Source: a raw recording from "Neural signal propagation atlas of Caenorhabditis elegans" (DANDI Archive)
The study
The authors activate single head neurons of C. elegans one at a time with light, image calcium across the head, and compare how activity passes between neurons with the anatomical wiring.

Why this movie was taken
It is one of many similar recordings (113 wild-type-background animals), made to sample many neuron pairs; nobody chose it for what it shows. The worm is an immobilized, awake L4 of strain AML462, with nuclear GCaMP6s (brighter when calcium is higher) and the light-activated actuator GUR-3/PRDX-2 throughout its neurons. Small spots are neuronal nuclei; much larger blobs are probably not neurons. Left: fluorescence. Right: change against the first 7 s, orange up, blue down, saturating at ±87%, each frame averaged with the one before. The clip covers 0 to 58.99 s, 119 frames, 2 volumes/s. One two-photon pulse is aimed at neuron AVEL at 7.3 to 7.8 s; a ring marks the aim from 3 s before, red during the pulse. Each frame is a maximum projection of about 25 planes, so depth is lost. Motion and bleaching are not corrected: movement gives paired orange and blue edges, and a flash only during the pulse can be laser artefact. Scale is not recorded; the view may be rotated or mirrored.

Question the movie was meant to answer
Does calcium change at the targeted neuron or in other head neurons around the pulse, and if so where, when and in which direction?

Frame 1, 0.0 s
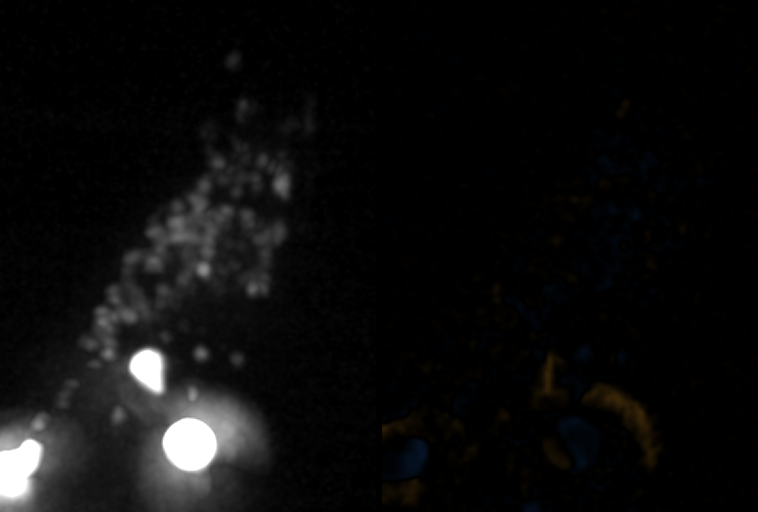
This is the head nervous system of an awake, immobilized L4 worm, seen as neuronal nuclei packed in ganglia around the pharynx and nerve ring, the neuropil where most head synapses and many gap junctions lie. The sparse nuclei at the narrow end are probably toward the nose, and the row trailing past the large bodies is probably the start of the ventral cord. Those bodies are probably non-neuronal, perhaps coelomocytes.

From other work, AVE neurons are premotor interneurons that integrate sensory and interneuron input and promote backward movement alongside AVA and AVD. The pulse aimed at AVEL should engage GUR-3/PRDX-2, which is thought to sense light-generated peroxide, depolarizing the cell and letting calcium in. If AVEL passes activity on, by synapses, gap junctions or diffusible signals, partner neurons should rise or fall, with nuclear GCaMP6s reporting this with some lag.

For now the network is unperturbed. Neuronal nuclei are dim, a few brighter, but resting brightness mixes calcium with reporter expression, so it does not rank activity. Change across the ganglia is weak and scattered, showing no strong departure from baseline calcium; the opposed edges at the large bodies suggest slight tissue movement.

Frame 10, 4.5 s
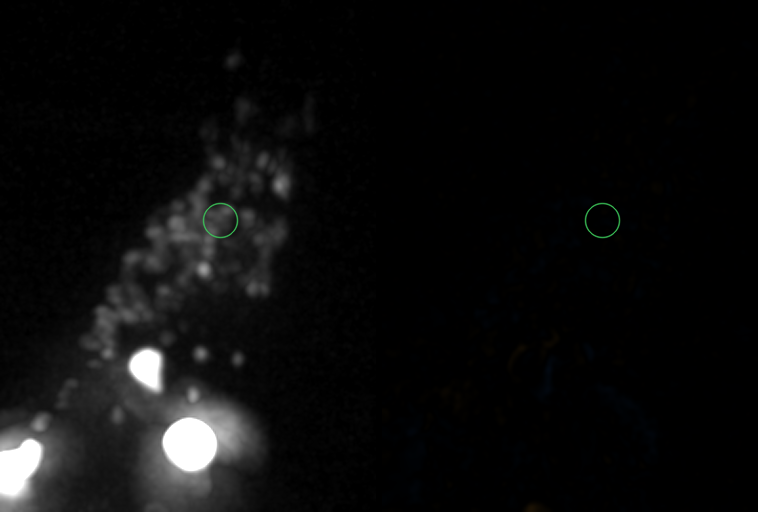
The head network stays at rest before the pulse: over these 4.5 s no neuronal nucleus brightens or dims beyond flicker, and the slight displacement around the large posterior bodies has settled. In other immobilized worms, AVE often joins AVA in spontaneous, seconds-long calcium rises tied to the backward-movement command. No such rise appears here at the aim point, now marked among the crowded ganglia near the nerve ring, so AVEL is probably holding a steady state, though whether that state is low or high cannot be read from brightness.

Quiet is not silence. Nuclear GCaMP6s smooths fast or small changes, and because this period is itself part of the baseline, steady activity would cancel out. Several nuclei overlap at the aim point in projection, so a later rise there could belong to AVEL or to a neighbour above or below it.

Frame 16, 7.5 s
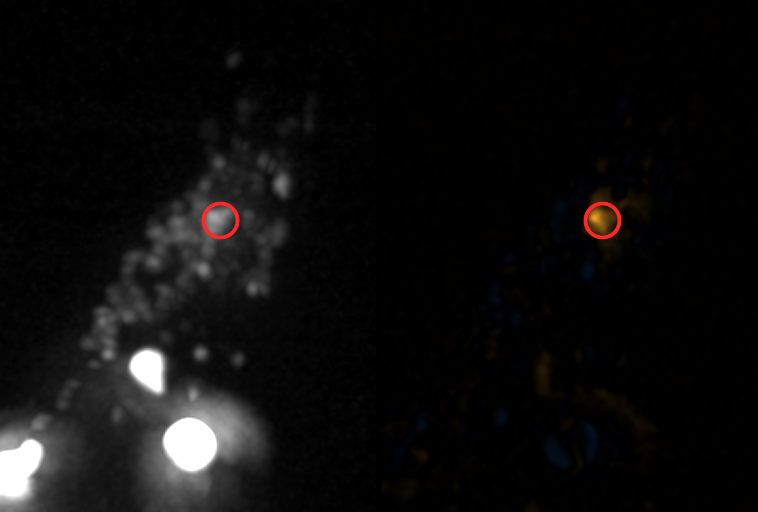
The pulse is now reaching AVEL, and fluorescence at the aim point jumps for the first time, from no change at 7.0 s to a compact bright spot with a fainter halo over the neighbouring nuclei. Whether AVEL's calcium has risen is still open. Peroxide made by the light would have to open GUR-3-dependent conductances, and calcium would then have to enter, reach the nucleus and bind GCaMP6s, all within about 0.2 s of onset. That is probably too soon for most of this jump, and the halo, which ignores cell borders, also suits light excited directly by the laser. A signal that outlasts the pulse would favour a real response.

No other nucleus stands out, so no spread to partners is visible yet. The weak dips in the posterior ganglia are close to flicker. Tissue shift has not settled, as I said earlier: paired edges returned at 5.0 to 5.5 s around two small posterior nuclei and the large bodies.

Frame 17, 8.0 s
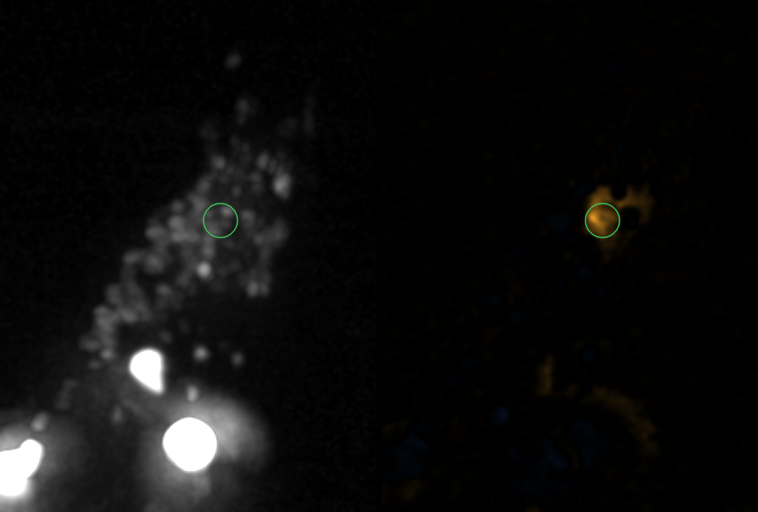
The pulse is over, and AVEL has not shown a calcium rise; instead, a nucleus inside the ring is left dimmer. The bright spot has gone from the fluorescence view within half a second, and just off the centre of the aim the signal is now about 35 to 40% below its level before the pulse. GCaMP6s needs longer than that to release calcium, and nuclear calcium usually clears more slowly still, so most of the jump was probably light excited by the laser. The loss is also too abrupt for calcium leaving a nucleus, and the surrounding nuclei have not moved, so the pulse probably bleached reporter in AVEL or an overlapping neighbour.

The change view still glows there largely because it averages in the pulse frame. The wider halo matches a faint haze at the aim point in this frame, probably stray light from the end of the pulse.

Elsewhere, one very faint nucleus among the small posterior ones sits slightly above its baseline, too weakly to call on one volume. No other nucleus rises or falls beyond flicker, and the faint paired edges at the posterior bodies fit slight tissue shift.

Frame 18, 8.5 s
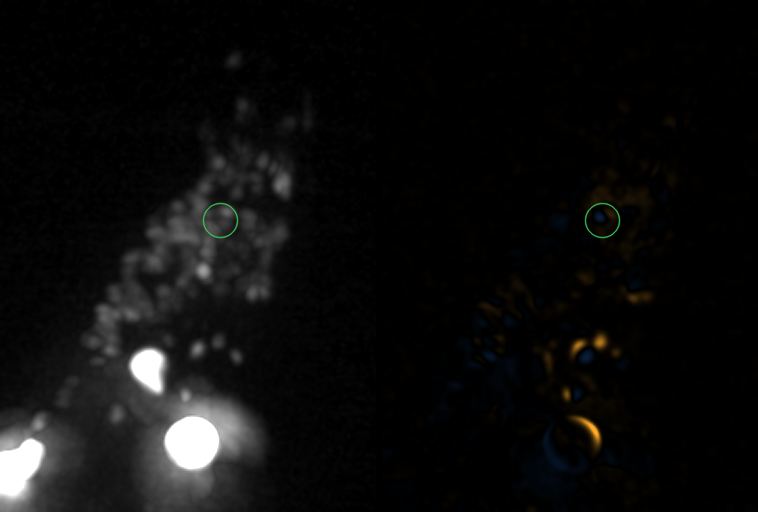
A small neuron among the sparse posterior nuclei has abruptly brightened, the first strong change outside the aim point after the pulse. Its nucleus was barely visible and is now about five times its earlier level, less than 1.5 s after pulse onset. Such a step suits a fast calcium rise in a cell with very low resting calcium. The tissue moves in the same half second, however, and a nucleus carried in from beyond the imaged depth could also appear this way; a shift within the stack would matter less, because the projection keeps the brightest plane.

Small posterior nuclei beside it slid a fraction to about one nuclear width, and the large body shifted the other way. These unequal movements suggest local deformation, probably a muscle or pharyngeal twitch. AVE promotes reversal, so a motor effect is conceivable, but similar smaller shifts came before the pulse. A dim nucleus far toward the nose also brightens a little.

AVEL shows no calcium rise: with the pulse frame out of the average, the aim point shows a dim spot, about 35% below its starting level, flanked by a weak bright edge. The nuclei around it have hardly moved, so bleached reporter fits better than displacement.

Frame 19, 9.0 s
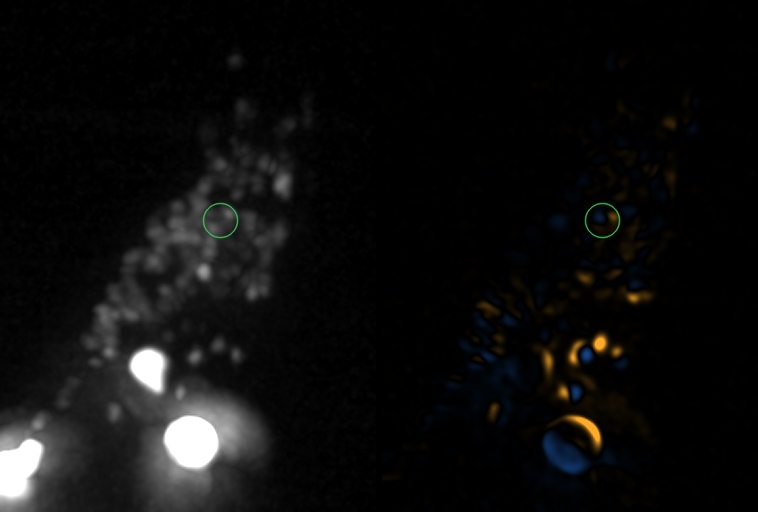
Calcium is probably rising in a few neurons while the posterior tissue is still deforming. The small posterior nucleus that appeared at 8.5 s climbs further, to between six and seven times its starting level, without a dim partner. Its steps of brightness are far larger than those of neighbours that slide about as much, so a calcium rise now fits at least as well as movement into view. A dim nucleus far toward the nose is nearly twice its starting level, and one just posterior to the aim point is up by almost half; both lie where the tissue has moved by less than a tenth of a nuclear width.

Much of the rest is movement. Small posterior nuclei slid again by less than a nuclear width, and fine paired edges run through the posterior ganglia, probably because a muscle or pharyngeal contraction pulls on the head unevenly.

AVEL itself shows no separable rise more than a second after the pulse. Its dim spot is about 40% below the starting level, with a clearer bright partner beside it, but the stillness of surrounding nuclei argues against simple displacement. Early rises elsewhere, without a visible one in AVEL, could be signal spread, direct effects of stray light on other actuator-bearing neurons, or spontaneous activity.

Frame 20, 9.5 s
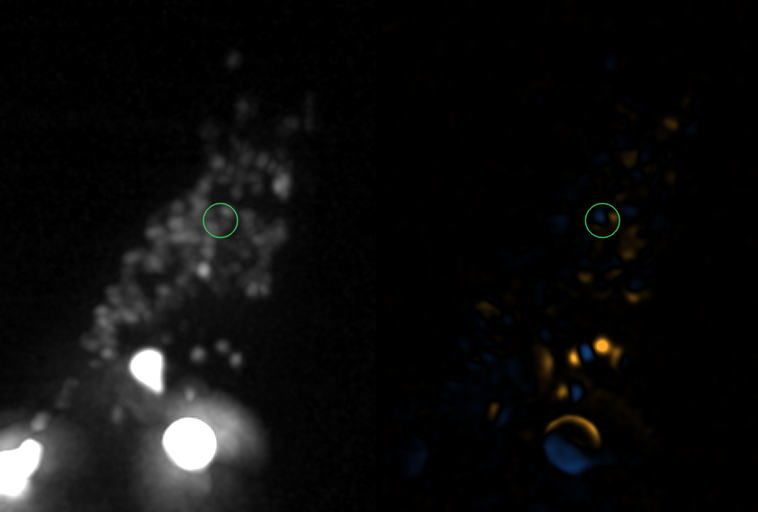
Several neurons are now raising calcium within two seconds of the pulse. The small posterior nucleus that appeared at 8.5 s reaches about seven times its starting level and stays in place while the tissue around it springs back. A contraction letting go should have removed a nucleus that had merely moved into view, so a calcium rise now fits best. A neuron anterior to the aim point starts to climb, up by more than half, and the one just posterior to the aim point is up by about 85%. These nuclei lie where the tissue is almost still and have no dim partners, so displacement does not explain them.

The elastic recoil itself is clear in the posterior nuclei, which move a fraction of a nuclear width to about one, mostly opposite to their earlier slide, as paired edges fade. That is what a brief muscle or pharyngeal contraction would probably leave behind.

AVEL shows no rise; its dim spot and weak bright partner persist. Rises in separate places this soon after the pulse are candidates for spread, but stray pulse light on other neurons carrying GUR-3/PRDX-2 could do the same.

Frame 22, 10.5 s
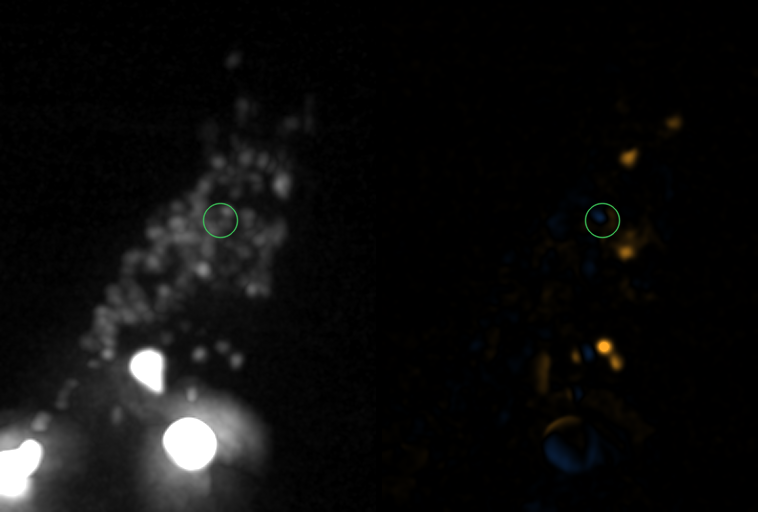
The head has nearly settled, and a group of neurons is left with raised calcium that displacement cannot explain. The neuron anterior to the aim point keeps climbing, to about two and a half times its starting level, and the increase just posterior to the aim point condenses into a compact nucleus that is raised by as much. The dim nucleus far toward the nose is already easing slightly after roughly doubling. All three began within about 2 s of the pulse, a plausible delay for signal spread read through nuclear GCaMP6s, although direct light on other neurons or a spontaneous episode would look similar.

The small posterior neuron that appeared at 8.5 s stays several times brighter than before, and begins to dim only a little, while nearby nuclei have largely returned. Fast onset and slow fall are what GCaMP6s would report after a brief burst of activity.

AVEL still shows no rise, so its role in these changes is unproven. Its dim spot persists while the bright partner has faded, which favours bleaching, or a real fall in calcium, over a displaced nucleus.

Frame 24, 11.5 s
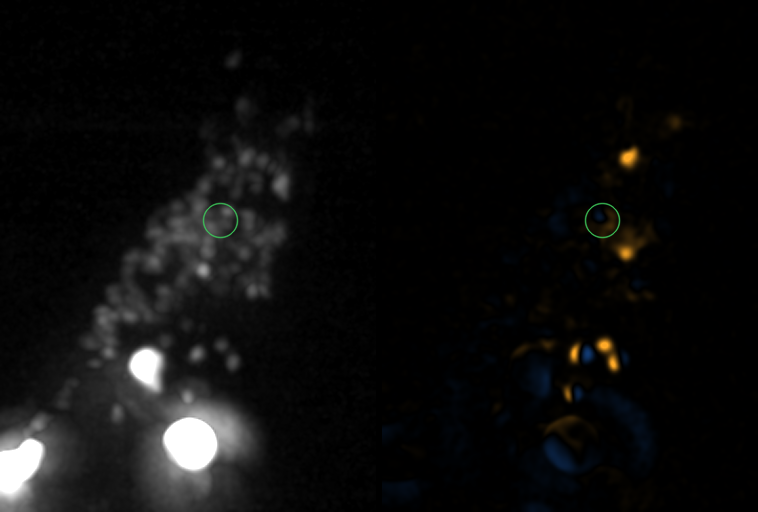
The anterior neuron's calcium is still ramping, now to more than three times its starting level, visibly in the fluorescence while it and its neighbours stay in place. The neuron just posterior to AVEL strengthens to about the same degree. A ramp over seconds is what nuclear GCaMP6s would show during sustained activity. The nucleus nearest the nose fades, so the three follow their own courses rather than one shared brightness change. At 3 to 4 s after the pulse, delayed signalling from AVEL, stray light on these cells and spontaneous activity all remain possible.

AVEL itself shows no clear rise. The dim spot holds near 40% below its starting level, and a weak bright crescent returns along the ring's edge. The ganglia there have moved by only a few hundredths of a nuclear width, so the crescent more probably belongs to a separate, overlapping nucleus than to AVEL sliding.

Posteriorly, the tissue deforms again: small nuclei slide a fraction of a nuclear width and paired edges return. The nucleus that appeared at 8.5 s has eased from its peak despite this renewed shift, so a calcium rise that is now clearing fits better than depth.

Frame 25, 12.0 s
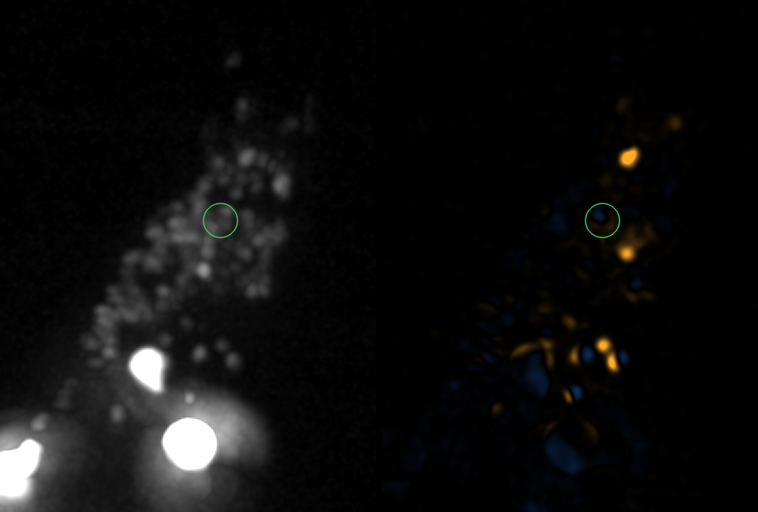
The neuron anterior to the aim point continues its calcium rise. Its nucleus is now more than four times its starting level without moving, after about 2.5 s of climbing, so activity there is probably sustained. The neuron posterior to AVEL holds at about three times its starting level, suggesting a plateau. More than 4 s after the pulse, neither can be tied to AVEL, which still shows no rise of its own; its dim spot persists beside a faint crescent.

A second small posterior neuron, between the ganglia and the nucleus that appeared at 8.5 s, begins to brighten, up by about half since 11.5 s. It lies in the region that is moving, so one volume more is needed to separate calcium from shift. The nucleus that appeared at 8.5 s remains several times its starting level and is falling slowly, which continues to look like calcium clearing.

The posterior tissue is still deforming: small nuclei shift unequally by well under a nuclear width and the haze beside the large body spreads. In the ganglia around AVEL, by contrast, nuclei barely move.

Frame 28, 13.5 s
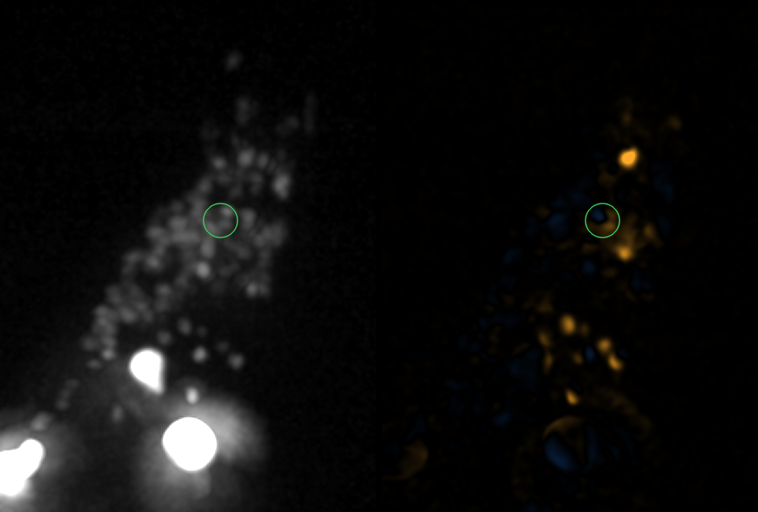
The neuron anterior to the aim point is probably near the top of its calcium rise. Its nucleus reaches about four and a half times its starting level by 12.5 s, then dims in place to just under four times by 13.5 s, as nuclear GCaMP6s would report when activity eases. The neuron posterior to AVEL also passes its peak and weakens, so the two may share an input, or coincide.

The small posterior neuron that appeared at 8.5 s has lost more than half of its increase, steadily and without moving away. A step up within a second and a smooth fall over several seconds are a calcium transient far more than a nucleus drifting in depth. Meanwhile the second small posterior neuron climbs to about three times its starting level, and a fainter nucleus touching it begins to follow. Activity is therefore passing from one set of cells to another, whether by signalling or by independent timing.

AVEL shows no clear rise almost 6 s after the pulse. Its dim spot is unchanged, while the adjoining crescent grows slightly where tissue is nearly still, which suggests a separate nucleus gaining calcium. Paired edges posteriorly are relaxing.

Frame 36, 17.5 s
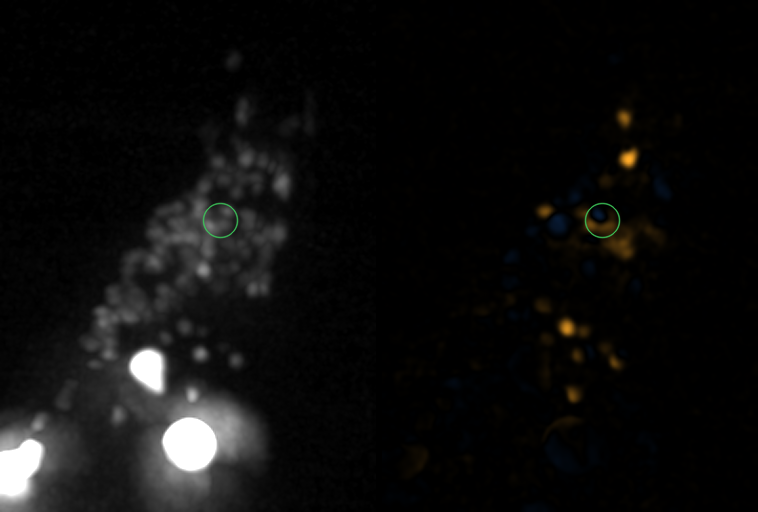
Activity is moving on to slower-rising neurons as the first responders wind down. The neuron anterior to the aim point stays high to 14.5 s and then declines unevenly, to about three times its starting level at 17.5 s. The one posterior to AVEL drops to about twice, and the small posterior neuron that appeared at 8.5 s keeps little of its increase. Falling calcium with slow reporter decay fits all three.

New rises overlap these declines. A more anterior nucleus climbs from about 13 s and nearly triples in place, the second small posterior neuron rises to 16 s and then eases, and a nucleus about three nuclear widths from the aim point more than doubles. Just beside that last one, a brighter nucleus dims by about 30%. This looks like a displaced pair, but the ganglia there are still to within a few hundredths of a nuclear width, so the two are probably different neurons, one gaining and one losing calcium.

AVEL's dim spot persists. The crescent along the ring brightens by more than half, probably a nucleus less than two nuclear widths from the aim centre. It could be a neighbour or AVEL itself if the aim was offset, so a slow AVEL response cannot be excluded.

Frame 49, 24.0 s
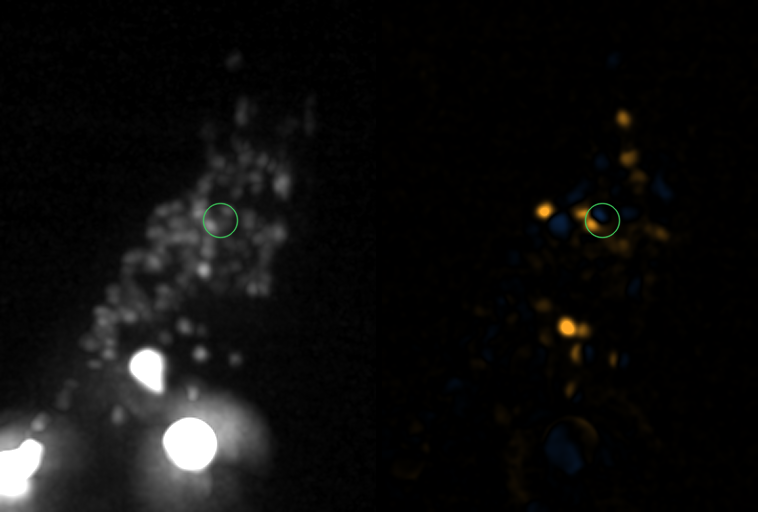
The slow neurons now dominate, and the early ones return toward baseline. The anterior neuron's excess falls from about twice its starting level to slightly under one, fastest between 19.5 and 21 s, and the small posterior neuron that appeared at 8.5 s is back at baseline by 24 s. The more anterior nucleus holds near three and a half times its starting level, so these cells are not locked together.

The second small posterior neuron climbs to more than four times its starting level with no dim partner, and the fainter nucleus beside it follows. The nucleus that began to rise some distance from AVEL reaches about three and a half times, while its neighbour only stays about 30% down. Unequal courses in tissue that hardly moves mean calcium gain in one neuron and loss in another, not displacement.

AVEL's dim spot is unchanged. Two nuclei at and just outside the ring's edge, including the crescent, have doubled since about 16 s. A slow climb like this could be AVEL, if its nucleus lies off the aim centre, or neighbours drawn in by network activity. The staggering over more than 10 s is late for direct synaptic spread and suits recruitment through several steps, a slow modulator, or a spontaneous change of network state.

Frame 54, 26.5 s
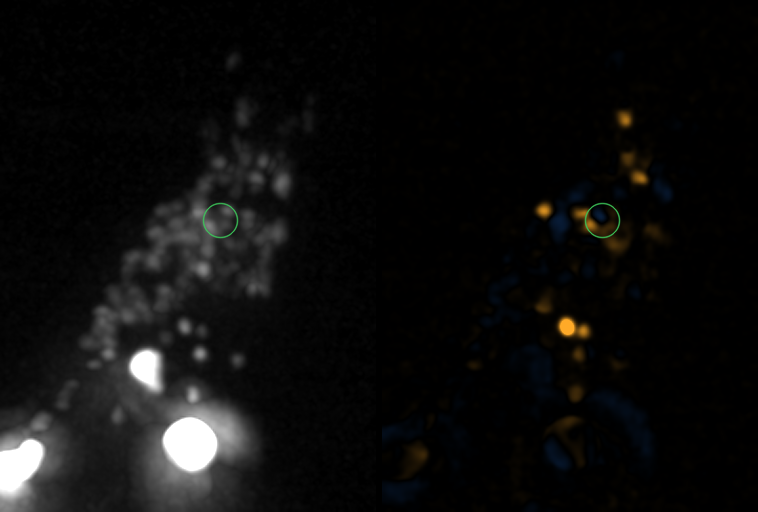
The second small posterior neuron reaches its highest calcium so far, more than five times its starting level, and the faint nucleus touching it rises with it. Both stay in place, so sustained activity fits better than refocusing. Elsewhere the balance is shifting: the anterior neuron keeps fading, while a nucleus between it and AVEL brightens to about twice its starting level from 24 to 26 s. It is close enough to other nuclei that a small change in overlap could contribute.

The slow riser some distance from AVEL eases from its maximum, while the nucleus beside it stays about a third below its starting level. That neuron's low signal persists independently of its bright neighbour, which supports a real fall in calcium.

The edge and broad glow of the large bodies weaken briefly at 26.5 s, with weak dips across the posterior ganglia. This is slight tissue movement, perhaps partly in depth, but the nuclei themselves have shifted by only a few hundredths of a nuclear width, too little to create the neuronal signals.

AVEL keeps its dim spot, and the crescent nucleus at the ring's edge remains about twice its starting level 19 s after the pulse.

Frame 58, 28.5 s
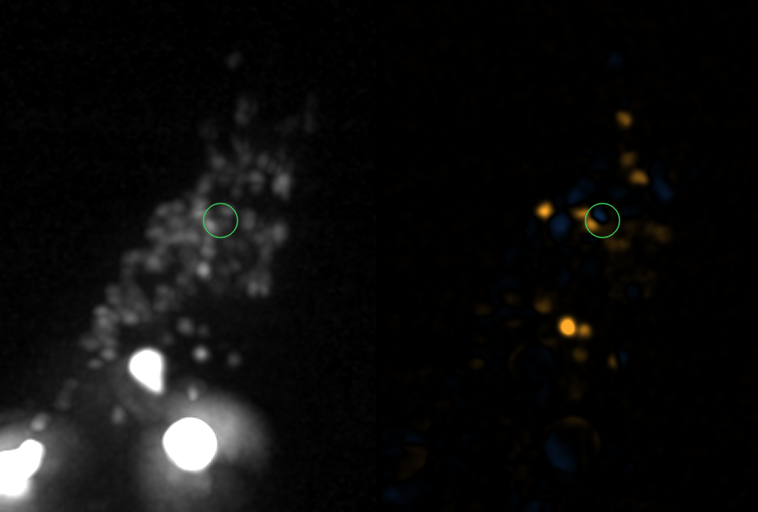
The same slow neurons stay active, and the tissue only trembles. The second small posterior neuron holds more than five times its starting level until 28.0 s, then reads lower in the single volume at 28.5 s, as does the faint nucleus touching it. Calcium cannot clear from GCaMP6s that fast, so the shared step is probably sampling or brief defocus laid over continuing activity. The slow riser some distance from AVEL recovers to its earlier level in that same volume, so the cells do not change together.

The glow beside the large posterior body recovers by 27.5 s and slips by a few percent at 28.0 s. Its edges tend to alternate between successive volumes, so part of this probably comes from how each volume samples depth rather than from muscle. Dips in the posterior ganglia mostly fade.

The neuron beside the slow riser remains about a third down. The anterior nuclei ease slightly. AVEL's dim spot persists 21 s after the pulse, and the crescent nucleus at the ring's edge is still about twice its starting level in the fluorescence.

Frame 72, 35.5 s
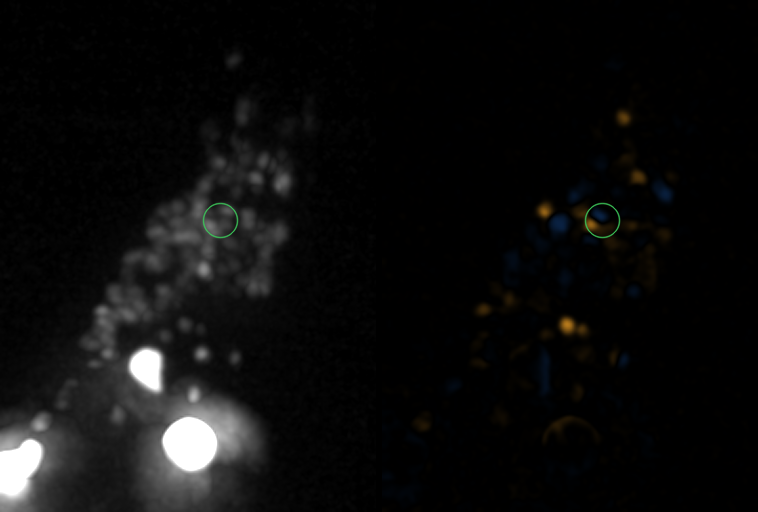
The slow neurons are now clearing calcium. The second small posterior neuron is still five times its starting level at 29.5 s and falls unevenly to about two and a half times by 35.5 s, almost without moving; the faint nucleus touching it fades too. Its drop at 28.5 s was therefore a momentary sampling loss within a real calcium event. The slow riser some distance from AVEL and the anterior nuclei also ease, and the crescent nucleus at the ring's edge begins to decline from twice its starting level.

Two nuclei go the other way. The one beside the slow riser and a bright nucleus in the anterior ganglia are now about 40% below their starting levels. Bleaching does not explain them, because the typical nucleus has lost only about 2%, and nor does movement, which is a few hundredths of a nuclear width. They are probably neurons whose calcium has fallen while others were active, as inhibition or a change of network state would produce.

Faint edges at the large bodies come and go without a trend. AVEL keeps its dim spot 28 s after the pulse. None of these late changes can be tied to AVEL, though they belong to the sequence that followed its stimulation.

